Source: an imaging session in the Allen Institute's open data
# A motor cortex neuron that earns water, falls silent for the drink, and often bursts when it is over

For 24 minutes, one neuron in a mouse's motor cortex controlled a water spout. The arrangement is meant to teach the brain to fire that cell on demand. Here the cell succeeded from the first trial, never measurably improved, and burst as readily between trials as during them.

What organised its activity most sharply was drinking. While the mouse licked, the cell and most of its recorded neighbours fell quiet. When the tongue stopped, seven of them tended to come back in two waves about two seconds apart. The cell may even have helped set the length of its own silence: a large burst pushed the spout closer, and at a closer spout the mouse licked for longer.

## The cells and the task

The recording comes from primary motor cortex, 125 µm below the surface, at the top of layer 2/3. Excitatory neurons in this layer combine sensory and other long-range input, connect with each other, and drive the deeper cells that send commands out of the cortex. In this seven-month-old female mouse they carried the calcium indicator GCaMP6s, which brightens for a second or so after a cell fires. Twenty-two hand-picked cells were imaged about 19 times a second, for three minutes before the task and then throughout it.

One of them, the conditioned neuron, drove the spout. Each trial began with the spout withdrawing and a tone sounding. Whenever the cell's brightness exceeded a threshold, the spout stepped toward the mouth, faster for a brighter signal. Eleven steps, about 6 mm, within ten seconds brought it into range, and a lick then released water. A wait followed, in which the cell could not move the spout. The wait ended only when the cell had stayed below threshold for half a second. From last lick to next tone it typically lasted 5.4 s.

The task also scheduled a pause of 1.1 to 5.6 s, starting 2.2 s after each reward or at once after a miss, which its records label as blue-light stimulation. No such light source is documented and no light showed in the signals. But the mouse had received two brain injections of unrecorded content, so stimulation cannot be ruled out.

In published work on this task, success rises over tens of trials and the conditioned neuron's response roughly doubles by trial 40, while most neighbours change little (Daie and colleagues, 2026, bioRxiv preprint, PMC12991118). The measurements below come from one session in one mouse whose earlier training is not documented. Activity is given as percent brightness above a cell's baseline. A burst means a rise from below 40% to above 80%. Burst rates are per minute of quiet time, when a new burst could begin.

## The conditioned neuron started well and then faded

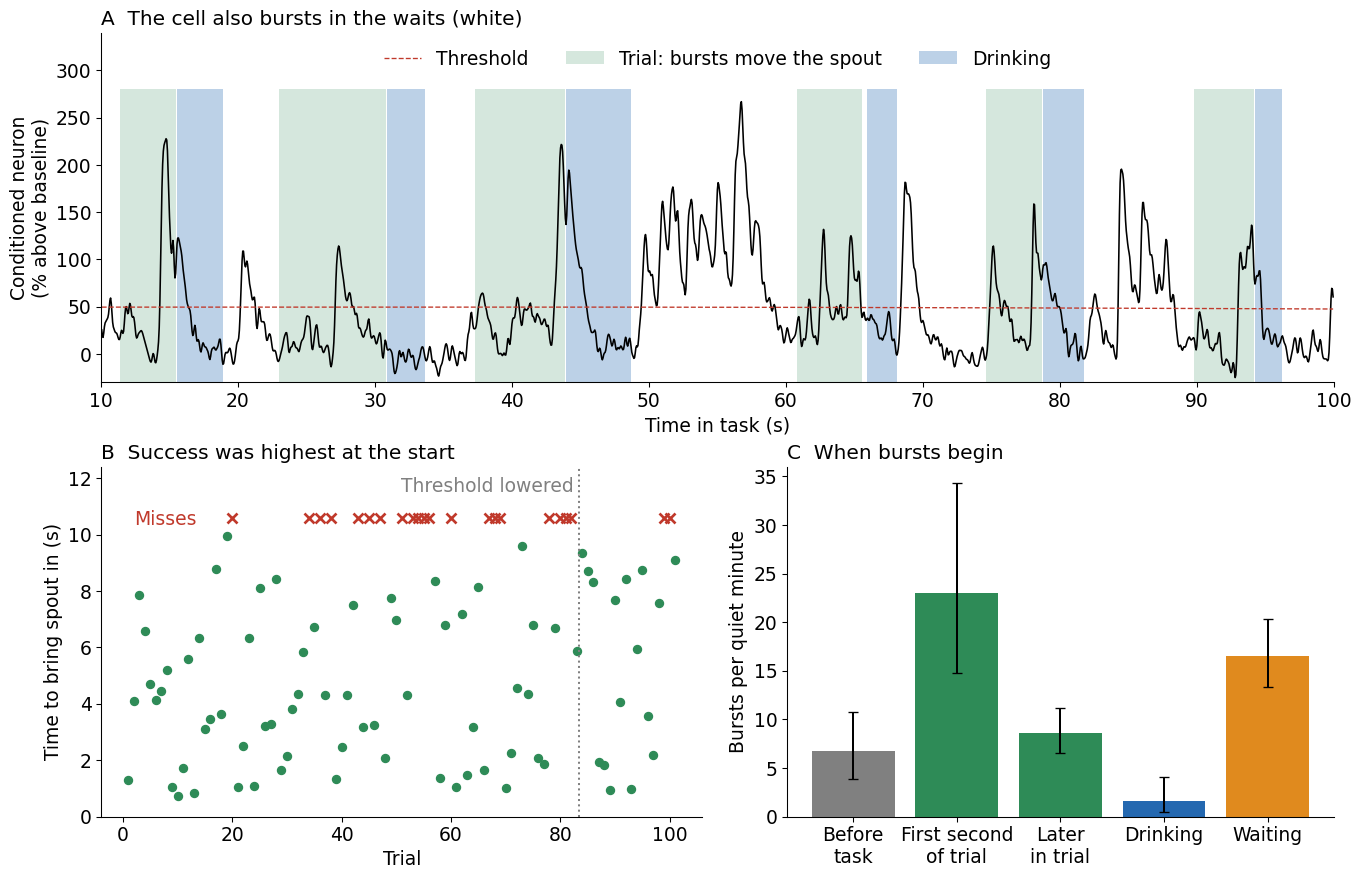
The cell earned water on 79 of 101 completed trials, taking a median of 4.3 s to bring the spout in. It won all of the first 19 and 36 of the first 40, but only 27 of the next 43 (panel B). Around trial 84 the threshold was lowered, and it won 16 of the last 18. Over the first 40 trials, neither its activity during trials nor the time to success showed a trend.

The cell was somewhat livelier once the task began. It burst 6.7 times per minute beforehand and 13.3 times per minute across the first ten trials, although its time above threshold rose only from 33% to 39%. The rate reached 17.9 in trials 21 to 30, a possible hint of reinforcement, but averaged only 9.3 in trials 41 to 83. At its lowest the cell produced no burst for about a minute, costing four trials in a row, while its neighbours as a group stayed near their usual level.

The cell also grew dimmer. Its baseline brightness fell by 7% between the early and middle trials, against less than 1% for the typical neighbour. A fixed threshold punishes a dimmer cell, and in a simulation of the spout, undoing the dimming recovered about half of the lost success. The cause could be optical, since the image drifted by about 2 µm in depth and 5 µm sideways. Yet the cell stayed dim when the focus came back near trial 70, and its baseline tended to sink when it fired less, so the dimming may itself partly reflect a loss of drive.

A likely reason for the absence of a learning curve is that there was little to learn. Played through the same simulation, the cell's activity from before the task would already have won about 60% of trials. The extra activity at task onset could reflect arousal or a habit from earlier sessions.

## Its bursts were not reserved for trials

Trials and waits each took up about 40% of the session. Trials contained 25% of the cell's above-threshold signal and waits contained 60%. Activity in the waits had a cost, because the next trial could not start until the cell calmed down. It delayed 58 trial starts by a total of 209 s, a seventh of the task.

The rules exaggerate this contrast, since activity ends a trial but prolongs a wait. A fairer comparison uses the first 3.5 s of each trial and the part of the wait that the cell could not prolong. The burst rates were then nearly identical, 13.7 and 13.4 per minute. Likewise, the simulated spout, which matched the real outcome on 92% of trials but was slightly pessimistic, succeeded 70% of the time on the true trials and 70% of the time on randomly placed ten-second stretches of nearby activity.

The cell did respond to the start of a trial. Its burst rate was 23 per minute in the first second after the tone and 8.6 thereafter (panel C, with 95% intervals). The rate was already about 20 just before the trial, as the cell rebounded from the enforced quiet, but it was one of ten cells that brightened at trial start by more than such a rebound would explain. The quickest of these reached half its response about 0.1 s after the spout began to withdraw, and the conditioned neuron took 0.4 s. Its response was the same size early and late in the session.

This suggests a cell with a standing tendency to burst, plus a brief push from the sound and movement that open a trial. With ten seconds available, that was usually enough.

## Drinking quieted most of the cells

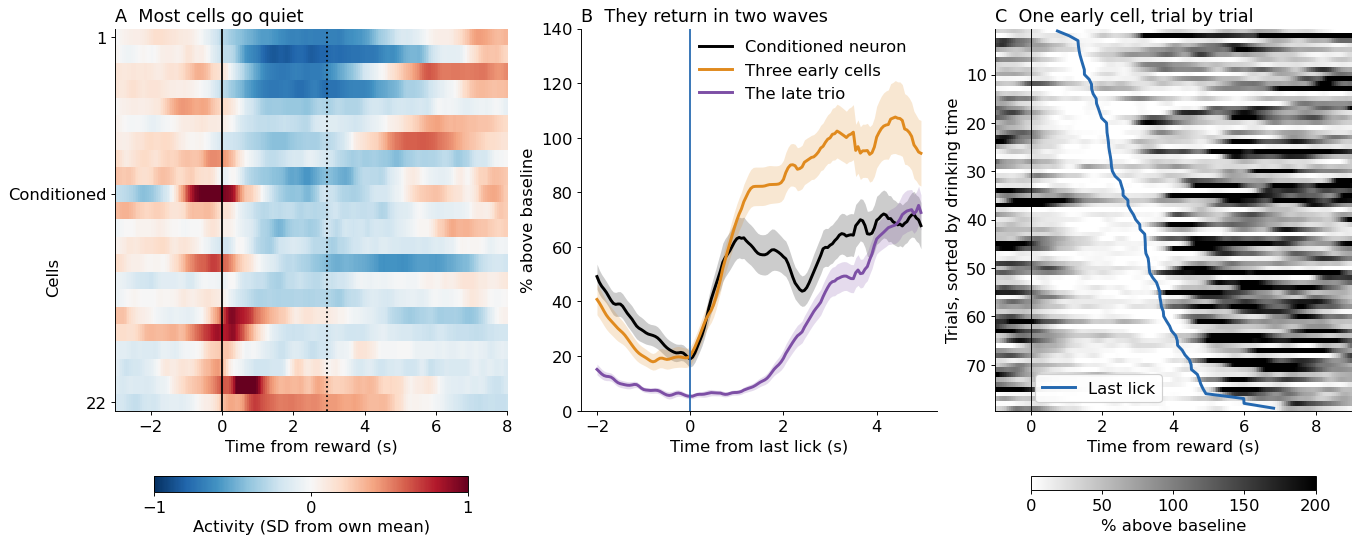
After each reward the mouse licked at nearly eight licks a second for a median of 3.0 s. From 1.5 s after reward until the last lick, the signals of 18 of the 22 cells fell below their own task average, typically to 39% of it (panel A, where the dotted line marks the typical end of drinking). Two cells rose above their average, and two did not change reliably. The conditioned neuron began only four bursts in 152 s of quiet time during drinking, a rate of 1.6 per minute against 16.6 in the waits.

A background shared by the cells, probably the glow of surrounding axons and dendrites, also dimmed by about five percentage points and could account for the smaller drops. Eleven cells, including the conditioned neuron, fell clearly further than this background, and 14 produced reliably fewer sharp calcium transients.

Three of the four most deeply silenced cells fell to 3%, 9% and 22% of their averages. They behaved as a group throughout the task and are called the trio here. They were also the only cells whose activity reliably dropped at the start of a trial.

Licking shifted the brain by about 1 µm, and displacement alone predicted up to a fifth of the variation in the trio's signals, so movement of the image is a serious rival. Two observations argue against it as the main cause. All the quieted cells were more active at moments of similar displacement outside drinking, though displacement was measured only once a second. And different cells recovered seconds apart.

These cells may therefore serve something the mouse stops doing when it drinks. In the mouth region of frontal motor cortex, by contrast, most lick-modulated pyramidal cells fire more during licking and only 15% are suppressed, although that study compared the onset of licking with rest and sampled mostly deeper layers (Journal of Neuroscience, 2023, PMC10255067). It also found that most lick-modulated fast-spiking inhibitory cells increase their firing. Local inhibition could produce the silence seen here, but so could the loss of excitatory input related to limb or body movement. Inhibitory cells were not recorded.

## The circuit restarted in two waves, timed by the last lick

Seven cells had a clear return, each coming back before the next trial after roughly 55 to 80% of rewards. Four came back early (panel B above). On those occasions the conditioned neuron regained a level of 60% above baseline a median of 0.9 s after the last lick, and three neighbours did so at 1.2 to 1.4 s. The trio stayed silent for longer and returned at 3.0 to 3.4 s. One early cell preceded one trio cell on 38 of the 49 trials in which both returned, while the order within a wave varied. The waves were a tendency: counting all rewards, the conditioned neuron was back within 1.5 s just under half the time.

A fixed delay after reward does not explain the timing, and neither does the start or end of the scheduled pause. Drinking lasted anywhere from 0.8 to 6.8 s, and the return moved with it (panel C). Each extra second of drinking postponed the conditioned neuron by 0.87 s (95% interval 0.49 to 1.06), and the other six cells by 0.5 to 1.2 s. The seven rarely returned before the last lick. Daie and colleagues also report activity locked to the end of drinking.

The restart left a trace of the previous outcome. In the two seconds before a new trial, nine cells differed according to whether the last trial had been rewarded. One early cell averaged 64% above baseline after a reward and 7% after a miss. On held-out trials, the 21 neighbours distinguished a previous reward from a previous miss with a score of 0.88, where 0.5 is chance and 1 is perfect. They did not predict the coming outcome (0.43).

This need not be a memory of success. The early cell's signal faded from 86% when the last lick was under five seconds old to 17% when it was over eight, and the spout also stayed nearer the face after rewards. A plausible guess is that the two waves follow a routine the mouse performs after drinking, such as readjusting its posture and then settling.

## A bigger burst was followed by a longer drink

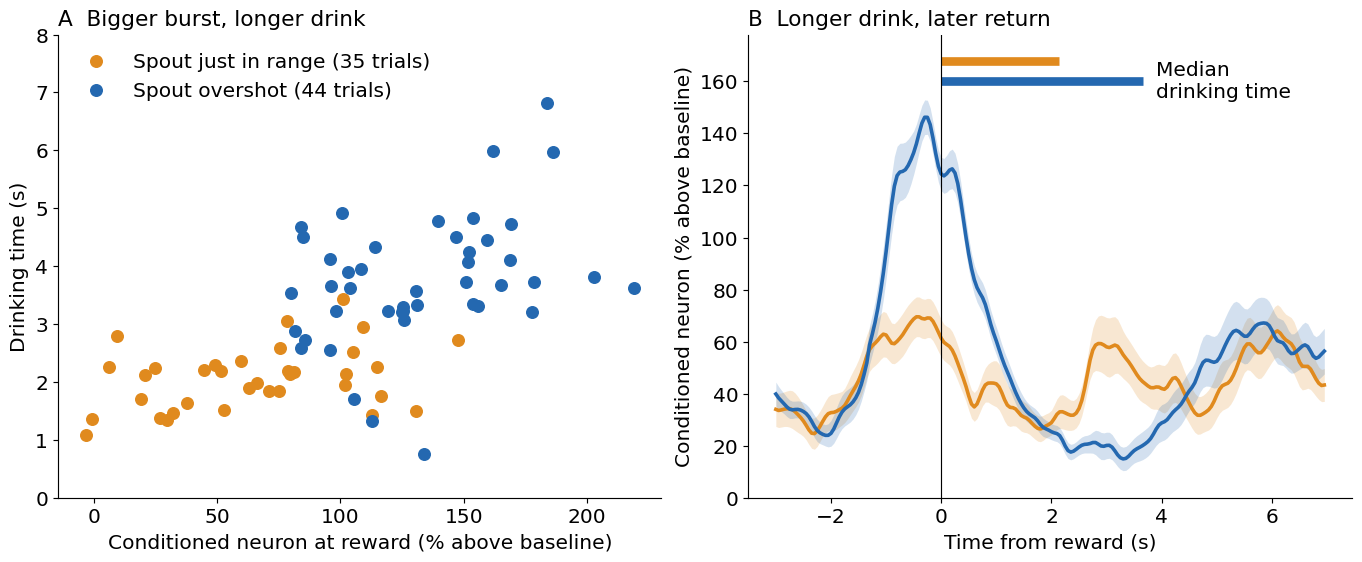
The water valve opened for the same time on every rewarded trial. Yet the conditioned neuron's brightness at the moment of reward predicted how long the mouse would go on licking, with a rank correlation of 0.63 across 79 rewards. No neighbour came close to so strong a positive relation (at most 0.32).

It would be tempting to read this as a signal of thirst or vigour, but much of it may have a mechanical explanation. On 35 trials the spout stopped after exactly the eleven steps needed. On the other 44, the burst carried it a further half to one millimetre. Bursts on those trials were about twice as large, 128% against 66% above baseline at reward, and drinking lasted 3.7 s against 2.1 s. Allowing for the number of steps halved the correlation to 0.31. A weak link remained, and spout position was never varied independently of the cell, so a shared influence of motivation remains possible.

A more distant spout might simply register fewer tongue contacts. But the brain movement that accompanies licking also lasted longer after an overshoot, and so did the neurons' silence, which suggests that the behaviour really changed. After an overshoot the conditioned neuron returned 5.0 s after reward instead of 3.7 s, and one trio cell returned at 6.9 s instead of 5.2 s.

The probable chain runs from cell to spout to tongue and back to cortex. A fraction of a second of extra firing would then alter the state of the local circuit five seconds later, by way of the outside world. Without the record of spout position, this could pass for a slow recovery process inside the cell.

## The trio led the conditioned neuron's bursts during the task

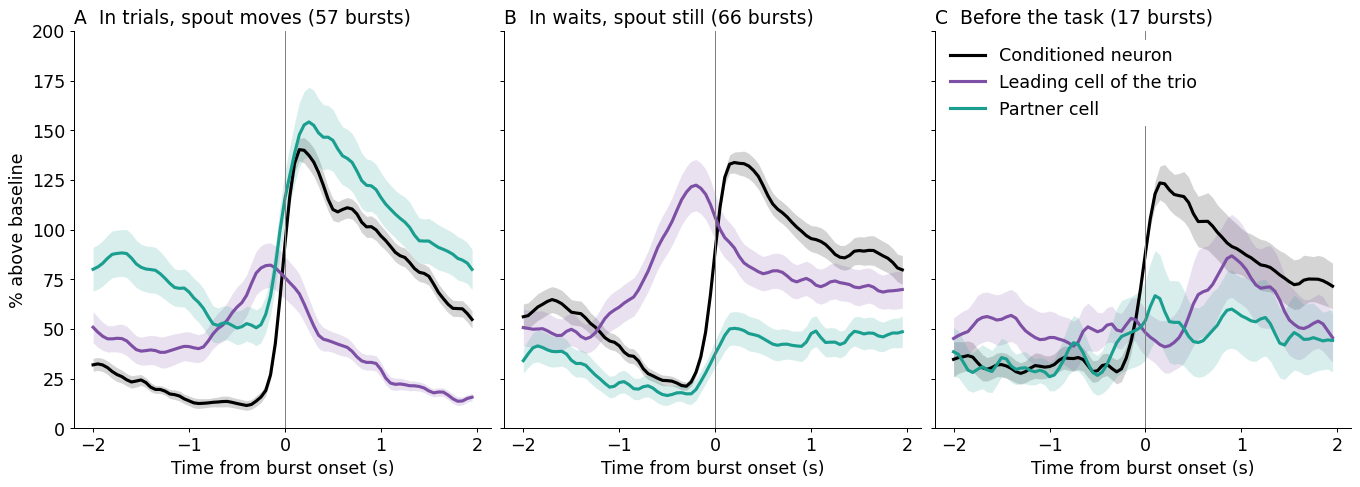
Once the circuit was running again, a faster order appeared. Two trio cells tended to become active about half a second before the conditioned neuron, and the third about 0.2 s before it. Their activity then dropped as the conditioned neuron fired. The clearest leader kept a lead of 0.4 to 0.6 s across seven successive stretches of the task, although the coupling nearly vanished in one. It led both during trials and during waits (panels A and B, which show bursts away from trial starts and drinking), so the sequence did not need spout movement or an imminent reward.

The leader's brightness rose by an average of 46 percentage points ahead of these bursts, and by 33 points when all task bursts are counted. Before the task it gave no such warning, changing by −3 points, though only 17 bursts were available (panel C). It was equally active overall in the two periods, so what seems to have changed was its timing.

The coupling was loose. Correlations at the best delay were only 0.11 to 0.22, though time-shifted controls stayed around 0.05 or below. The leader rose by more than 30 points before just under half of the bursts in panels A and B, against one in six by chance. A burst in the leader was followed within a second by a conditioned burst only 25% of the time, against 18% by chance. The leader is thus a frequent prelude to a burst and a poor trigger for one.

Another cell, the partner, fired simultaneously with the conditioned neuron. It rose by 90 points with bursts during trials and by only 27 with bursts during waits (p = 0.001), although the conditioned bursts were of similar size. It also brightened around isolated spout steps, so sensory feedback may contribute. However, it began rising no later than the spout moved, which suggests that input specific to the trial also reaches it.

Daie and colleagues propose that learning this task reroutes preparatory activity toward the neurons that control the conditioned cell. An early group handing over to the conditioned neuron fits that picture. But the sequence was present in the first three minutes of the task and did not strengthen, which favours an existing pattern over one learned that day. Delays of half a second are also far too long to reflect a single synapse.

## The task kept part of the earlier pattern of co-activity

The cells were largely independent. The average correlation between two of them was 0.02 before the task and 0.05 during it, so the shared background and any uniform arousal signal were small beside the cells' own bursts. The simultaneous activity of all 21 neighbours predicted only 9% of the variation in the conditioned neuron on held-out data.

Pairs that were active together before the task nevertheless tended to remain so. Across 231 pairs, the two patterns correlated at 0.40, where shuffling cell identities rarely exceeded 0.14. The task also added structure of its own. Three-minute stretches of the task resembled each other (typically 0.50) more than they resembled the earlier period (0.21 to 0.41). Correlations within the trio rose from between 0.01 and 0.35 to about 0.5, and stayed at 0.35 to 0.46 with drinking and its aftermath left out. Three cells more than doubled their average activity, including two of the early returners, while two others lost more than half.

The simplest account is a stable set of shared inputs and local connections, used in different proportions as the mouse's behaviour changes.

## What remains open

The main unknown is what the body was doing. Movement-related activity is widespread in the mouse brain and especially strong in motor-associated regions (Nature Neuroscience, 2025, PMC12779545), and only tongue contacts were available here. The silence, the two waves and the half-second sequence could all mirror movements of the paws or trunk. Cell positions were also unavailable, so it is not known whether the trio are close neighbours, and 22 chosen cells cannot give proportions for the whole layer.

Within those limits, the session shows that a high success rate can arise without a cell confining its firing to the trials. The conditioned neuron took part in a cycle of bursting, drinking and restarting that it shared with its neighbours, and the trials collected whichever bursts fell inside them.

